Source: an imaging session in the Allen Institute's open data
# Flash cells and film cells: two ends of a spectrum in the middle of mouse visual cortex

Photographs and films of the natural world might be expected to drive the same neurons. In this block of primary visual cortex, about a quarter of the excitatory cells strongly favoured one or the other. One cell in six became intensely active when photographs replaced each other three times a second, and did little during a film. Another group did the reverse.

The difference extended beyond vision. In front of a blank screen, before any photograph had been shown, the cells that preferred photographs were busiest when the mouse was least aroused, and quietened whenever its pupil dilated. They also missed most of the boost that movement gave their neighbours. And they were three to four times as common at the top of the imaged block as at its bottom, only 80 µm deeper. A cell's visual preference, its relation to brain state and its depth were thus partly linked.

## The circuit and the experiment

Signals from the eye pass through the thalamus to layer 4 of primary visual cortex, and from there to layer 2/3, which sends them on to other cortical areas. This session from the Allen Institute's V1 Deep Dive sampled six planes between 242 and 322 µm below the surface. That is probably lower layer 2/3 and the beginning of layer 4, although no anatomical marker fixes the border.

The animal was a male mouse of nearly five months whose excitatory neurons made the calcium indicator GCaMP6s. Each plane was imaged six times a second for an hour. Many neurons showed up in more than one plane, and 1,447 outlines came down to 892 cells. "Activity" here means firing inferred from a cell's calcium signal after removing the glow of the surrounding axons and dendrites, the neuropil. Its ratios are not exact ratios of spikes.

The mouse had no task. It saw drifting gratings, either full-screen or in a small patch, sparse flashing spots, a repeated two-minute film and five minutes of grey. It also saw two blocks of photographs: a loop of 12 shown 40 times, and later a set of 118 shown eight times. It was a sedentary animal that moved its wheel about 6% of the time, so this is mostly a portrait of cortex in quiet wakefulness.

The standard responses were present. Of all cells, 39% were tuned to full-screen gratings, 18% had a receptive field that spots could map, 24% distinguished among the 118 photographs and 47% followed the film reproducibly. Mean activity was 1.6 times its grey-screen level during full-screen grating blocks, 2.3 times during the film and about 3.5 times during photographs.

## Some cells favour photographs, others the film

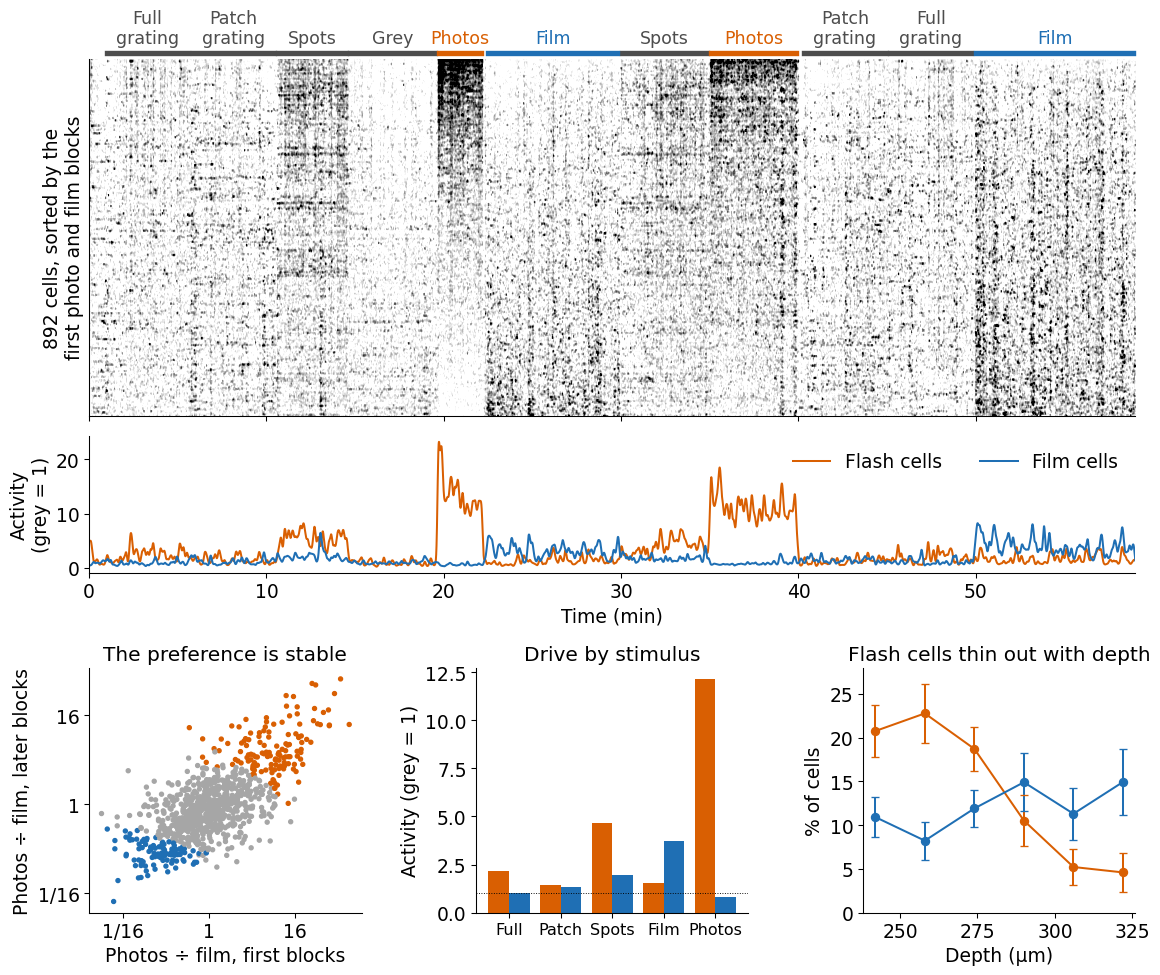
I call a neuron a flash cell if it was at least three times as active during photographs as during the film, and a film cell if the reverse held. There were 140 flash cells (16%) and 104 film cells (12%). They are the two ends of a continuous distribution, with most cells in between. The ranking of cells is firmer than these shares or the ratios below: depending on how firing is inferred, flash cells make up 2–20% and film cells from under 1% to 25%.

Flash cells ran at 12 times their grey-screen activity during photographs and 1.5 times during the film. They supplied half of all activity during photographs and a tenth during the film. They produced about three large calcium transients a minute in the first case and 0.4 in the second. Film cells ran at 3.7 times their grey level during the film and stayed near the grey level during photographs.

Choosing extremes exaggerates such contrasts, but the preference survived an independent test. Measured in the first photograph and film blocks, it predicted the preference in the later pair (correlation 0.68), although most of the photographs were different. Cells picked on the first pair alone kept a median preference of about threefold, in both directions. The ranking of cells barely changed when only still periods with a similar pupil size were compared (correlation 0.95), and it was present before any neuropil was removed.

Flash cells did care about content: 60% distinguished among the photographs, against 9% of film cells. Yet even the less preferred half of the photographs drove them nearly five times as hard as the film did on average. Their best photographs drove them over six times as hard as their best moments of film. One explanation is that they favour abrupt change, which a stream of unrelated pictures supplies constantly. But not every change sufficed: the cut where the film restarted, like the onset of a full-screen grating, lifted them to only about 2.5 times their grey level. Contrast and detail may matter too, and were not compared between photographs and film.

## Flash cells mark changes, and they tire

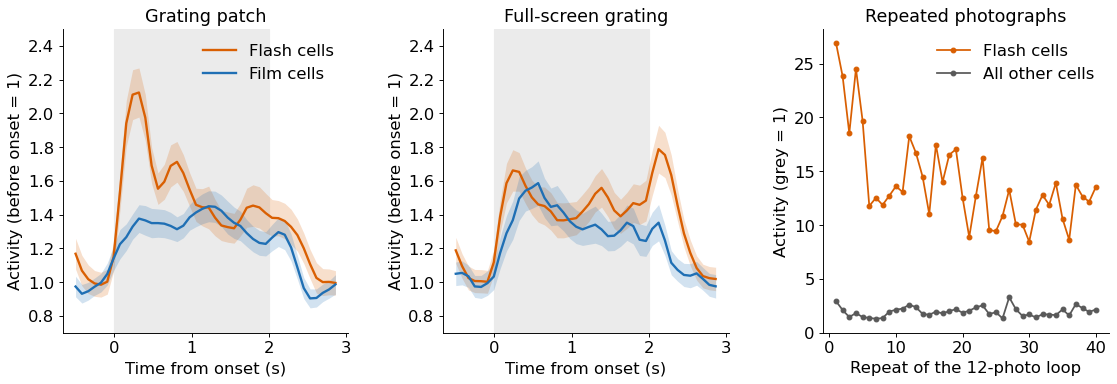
Stimuli that played no part in defining the groups give some support to a preference for change. Flashing spots raised flash cells to 4.7 times their grey level and film cells to 2.0 times. When a grating patch appeared, flash cells jumped to 2.1 times their preceding activity within half a second and sank to 1.4 times while it kept drifting. Film cells rose to 1.3 times and stayed there. When a full-screen grating vanished, flash cells gave a second burst as large as the first, which film cells lacked. Flash cells also leaned towards coarse patterns: 81% of the tuned ones preferred the wider of two stripe widths, against 59% of tuned film cells.

The contrast was not absolute. During full-screen gratings both groups kept responding, and the flash cells faded no more than the film cells.

Over tens of seconds, flash cells weakened. In the last 20 repeats of the 12-photograph loop they were half as active as in the first five, and 83% of them declined. The rest of the population held steady, including 60 other cells that the loop drove strongly. Pupil size was the same in the two periods. The steepest drop did coincide with a brief dilation and an eye movement, so its timing should not be read as a rate of adaptation. In the second photograph block, flash cells again fell, by 28% after the first pass, while other cells fell by 14% as long as the mouse stayed still.

Synapses that depress with use, or inhibition that arrives just after excitation, would make a cell favour change and weaken under repetition. Both are plausible here, and neither was measured.

## On a blank screen, flash cells quieten with arousal

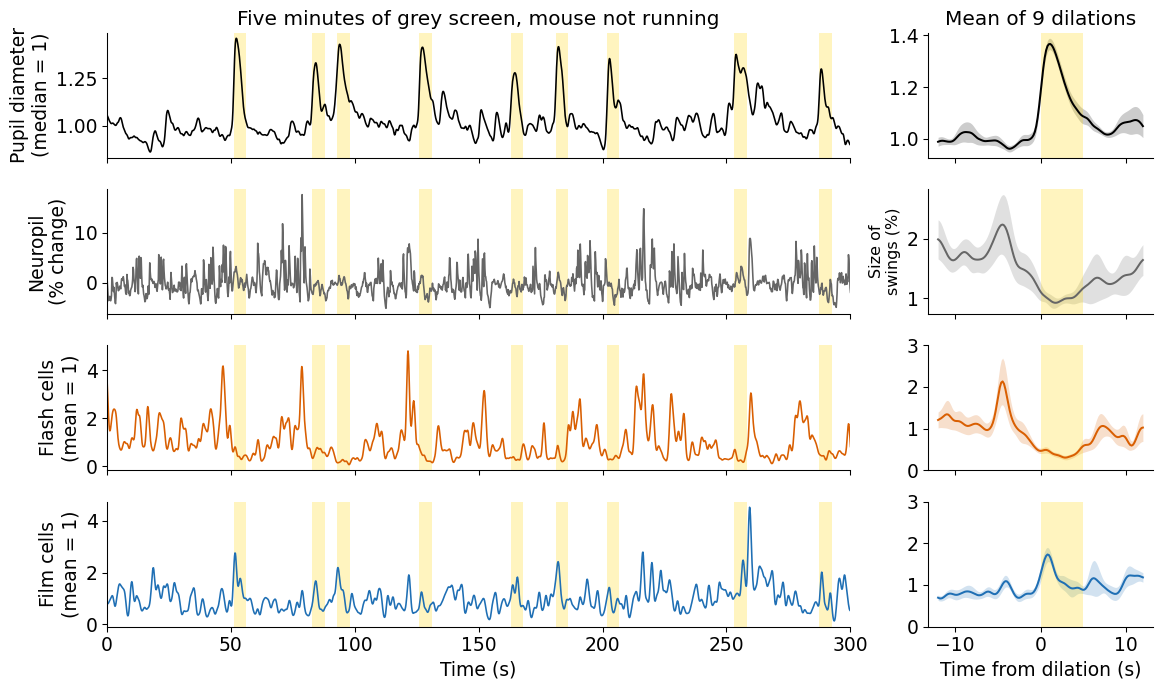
During five minutes of grey the mouse did not run, but its state kept cycling. Nine times, a median of 32 seconds apart, the pupil widened by about 37% and then shrank. Between these dilations the neuropil broke into brief bursts, visible in its average over the whole block. Of 35 bursts, 20 fell in the quarter of the time when the pupil was smallest and two in the quarter when it was largest. During a burst, flash cells were two to three times as active as usual, while film cells rose 1.4-fold.

In the five seconds after a dilation, flash cells ran at about a third of their activity a few seconds before it. Their fall began before the pupil widened. Film cells rose by 43%, mostly within the first two seconds. Each group moved in its own direction in eight of the nine dilations, and both changes exceeded those at arbitrary times. The remaining cells showed no significant net change. Overall, flash cells were about three times as active with a small pupil as with a large one. Across all 892 cells, the more a cell favoured photographs, the more negatively it followed the pupil on grey (rank correlation −0.30).

Bursts of neuropil light could leak into a cell's signal and imitate this result. However, the large transients that most surely come from the cell itself behaved the same way. Flash cells produced 68 in the small-pupil quarter and 10 in the large-pupil quarter. Film cells produced 34 and 57. The flash cells' relation to the pupil held whether neuropil was left in or removed in excess. The film cells' rise appeared only after its removal, and is the less secure half of the result. It could also be a visual response, since it peaked just as the pupil was admitting almost twice as much light.

Other work has shown that slow cortical rhythms strengthen as the pupil constricts, and that rapid dilations accompany activity in noradrenaline-releasing axons (Reimer and colleagues, 2016, PMC5105162). The cycle seen here is probably that one. My guess is that a spontaneous burst and a new photograph look alike to a flash cell, since both deliver a sudden volley of synchronous input. Arousal would then quieten these cells mainly by abolishing the bursts.

## Movement lifts the population but splits flash cells

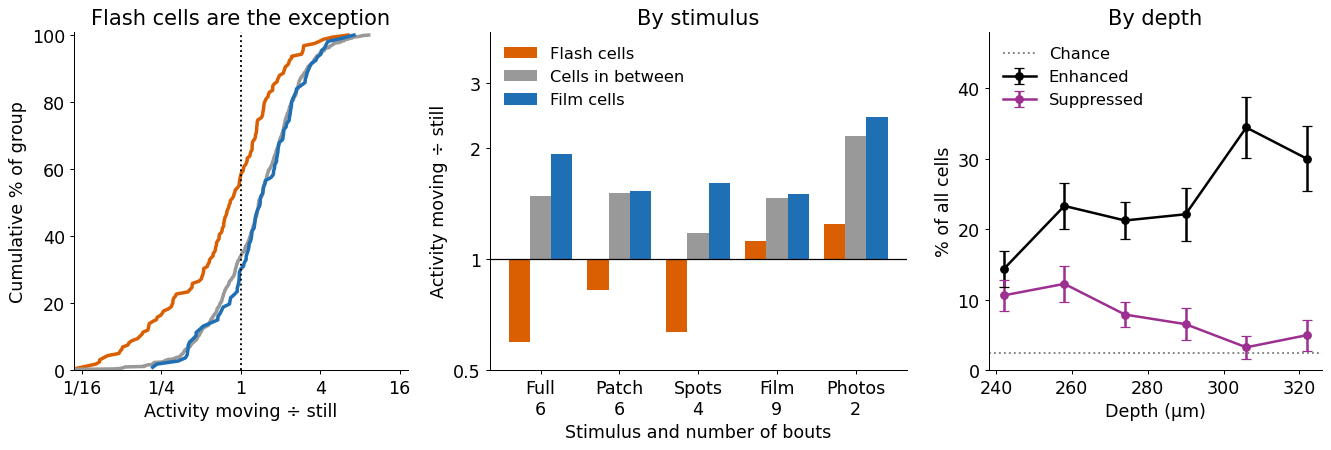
The mouse moved in 27 short bouts, mostly shuffles and slow walks, during which its pupil was 50–60% wider. Movement and arousal therefore cannot be separated. For comparable stimuli, population activity rose by 39%. That average combines 23% of cells that were significantly enhanced, typically two- to threefold, with 8% that were suppressed, typically to a third or less. Chance would give 2.5% of each. A cell's modulation in early bouts predicted its modulation in late ones (rank correlation 0.40).

Film cells behaved much like the majority. Their activity rose 1.6-fold, against 1.5-fold for the cells between the two groups, and in both sets about a quarter were enhanced and 3–5% suppressed. Flash cells were the exception, with no net gain: 14% were enhanced and 25% suppressed. Film cells gained more than flash cells in 24 of the 27 bouts. The difference remained, somewhat smaller, when cells were classed using only the first photograph and film blocks, in which the mouse hardly moved.

Movement did not simply switch flash cells off. It cut their activity to about 0.6 times during full-screen gratings and spots, but raised it 1.1- to 1.3-fold during the film and during the two bouts that fell among photographs. This would fit two opposing effects: the loss of burst-driven activity, and a general increase in visual gain. Suppression is also the harder effect to measure, because the neuropil brightened during movement. Suppressed cells stayed nearly flat in raw brightness while their surroundings rose.

In the thalamus, locomotion is reported to favour cells that respond to fine patterns and cells with transient responses to light (Aydın and colleagues, 2018, PMC6242985). The first agrees with the weak gain of the coarse-preferring flash cells. The second does not, so a simple copy of thalamic modulation is probably an incomplete explanation.

## The mixture changes within 80 µm

The right-hand depth panels of the first and fourth figures show two trends. Flash cells made up 20% of neurons at 242–274 µm, 11% at 290 µm and 5% at 306–322 µm. Film cells stayed about level, at 11% in the upper planes and 13% in the deepest. Over the same distance, cells enhanced by movement rose from 20% to 32%, and cells suppressed by it fell from 10% to 4%, near the chance level.

Deeper images are hazier, which could hide a class of cells. But among the cells with the cleanest signals, flash cells still fell from 25% to 8%. The shift in preference appeared in both pairs of blocks and in each third of the imaged field. The share of cells following the film was nearly constant with depth, at 42–50%. The movement trend deserves more caution, because the neuropil showed it too.

Layer 2/3 neurons are known to change gradually with depth, the deeper ones receiving more of their input from layer 4 and the upper ones more from within their own layer (Weiler and colleagues, 2022, PMC10068292). Flash cells may be neurons dominated by that local network, which would also explain their part in spontaneous bursts. The decline near 290 µm could mark the approach to layer 4. Both ideas are guesses. At any one depth the two groups were intermingled, although flash cells were half as common in one third of the field as in the rest.

## The previous picture seems to matter, while the previous grating leaves no clear fatigue

The 118 photographs came in two fixed orders, so each picture had two possible predecessors. Among the 212 cells that distinguished the pictures, responses on single passes agreed better when the order was the same (correlation 0.16) than when it differed (0.09). This held for 74% of those cells, and about equally for flash cells and others.

Lingering calcium can produce such an effect. Simulated cells with no memory and a slow indicator reproduced it entirely. A stricter measure, the fresh rise in calcium after each picture, separated the two better. Real cells kept 58% of their agreement across orders (95% interval 51–66%), while the simulated cells kept 72–91%. Part of the effect is therefore probably neural. With almost no gap between pictures, a cell may respond to the difference between one picture and the last. No learning of the sequence is needed to explain this.

Gratings were separated by a second of grey, and they left no detectable fatigue. A cell's response to an effective grating was about 20% larger when the previous grating had also been effective. That excess could be residual calcium, since it vanished if the calcium was assumed to fade more slowly, and it could hide a weak fatigue.

## A few cells prefer an empty screen

Twenty-three cells (2.6%) were more active in both halves of the grey period than during any kind of stimulus. Only one was a flash cell. A similar set of 20 cells, chosen on half the data, confirmed the effect in the other half. They fell to 23% of their grey activity during the photograph loop, 26% during spots, 43% during full-screen gratings and 61% during the film. As a group they were also strongly active before the first stimulus, when the screen was presumably grey. That was some 15 minutes before the grey period, which argues against slow drift.

These neurons resemble the suppressed-by-contrast cells known from the retina and thalamus. They may inherit that signal, or they may be spontaneously active cells that visual stimuli reach mainly through inhibition. Weaker suppression is hard to count in so quiet a population. Full-screen grating blocks lowered the signal of 5% of cells below grey, but of 23% if less neuropil was removed.

## A small patch reaches only part of the block

Receptive fields moved in order across the tissue, by nearly three spot widths from one side to the other. The grating patch tuned 9%, 23% and 35% of cells in successive thirds along that axis, while full-screen gratings tuned 37%, 37% and 43%. The patch probably missed the receptive fields at one end. The eye added its own displacement: between the two extreme fifths of gaze position, receptive fields shifted on the screen by almost one spot width.

Large stimuli suppress many neurons in this area, an effect usually attributed to inhibition recruited from the surround. Here, in the best-covered third, 28% of grating-tuned cells responded at least twice as strongly to the patch as to the full screen, as that mechanism predicts. But 43% did the opposite. With the patch off-centre and the eye wandering, this is not good evidence that surround suppression is weak at this depth.

## What this one session suggests

The firmest result is that neighbouring excitatory cells differ greatly, and stably, in whether a stream of photographs or a film drives them, and that this preference predicts part of their behaviour when there is nothing to see. The link to arousal rests on nine dilations and 27 bouts of movement, and the depth trend on one column of one mouse.

If the pattern is general, arousal changes which cells carry the activity of this part of cortex as well as how strongly they fire. Here flash cells supplied 21% of it at rest and 14% during movement, for comparable stimuli, and the share they lost went to the rest of the population broadly. My guess is that a resting cortex leans more on cells that report sudden, coarse change. Showing the same footage both smoothly and as shuffled stills, to a mouse that both rests and runs, would test that idea.

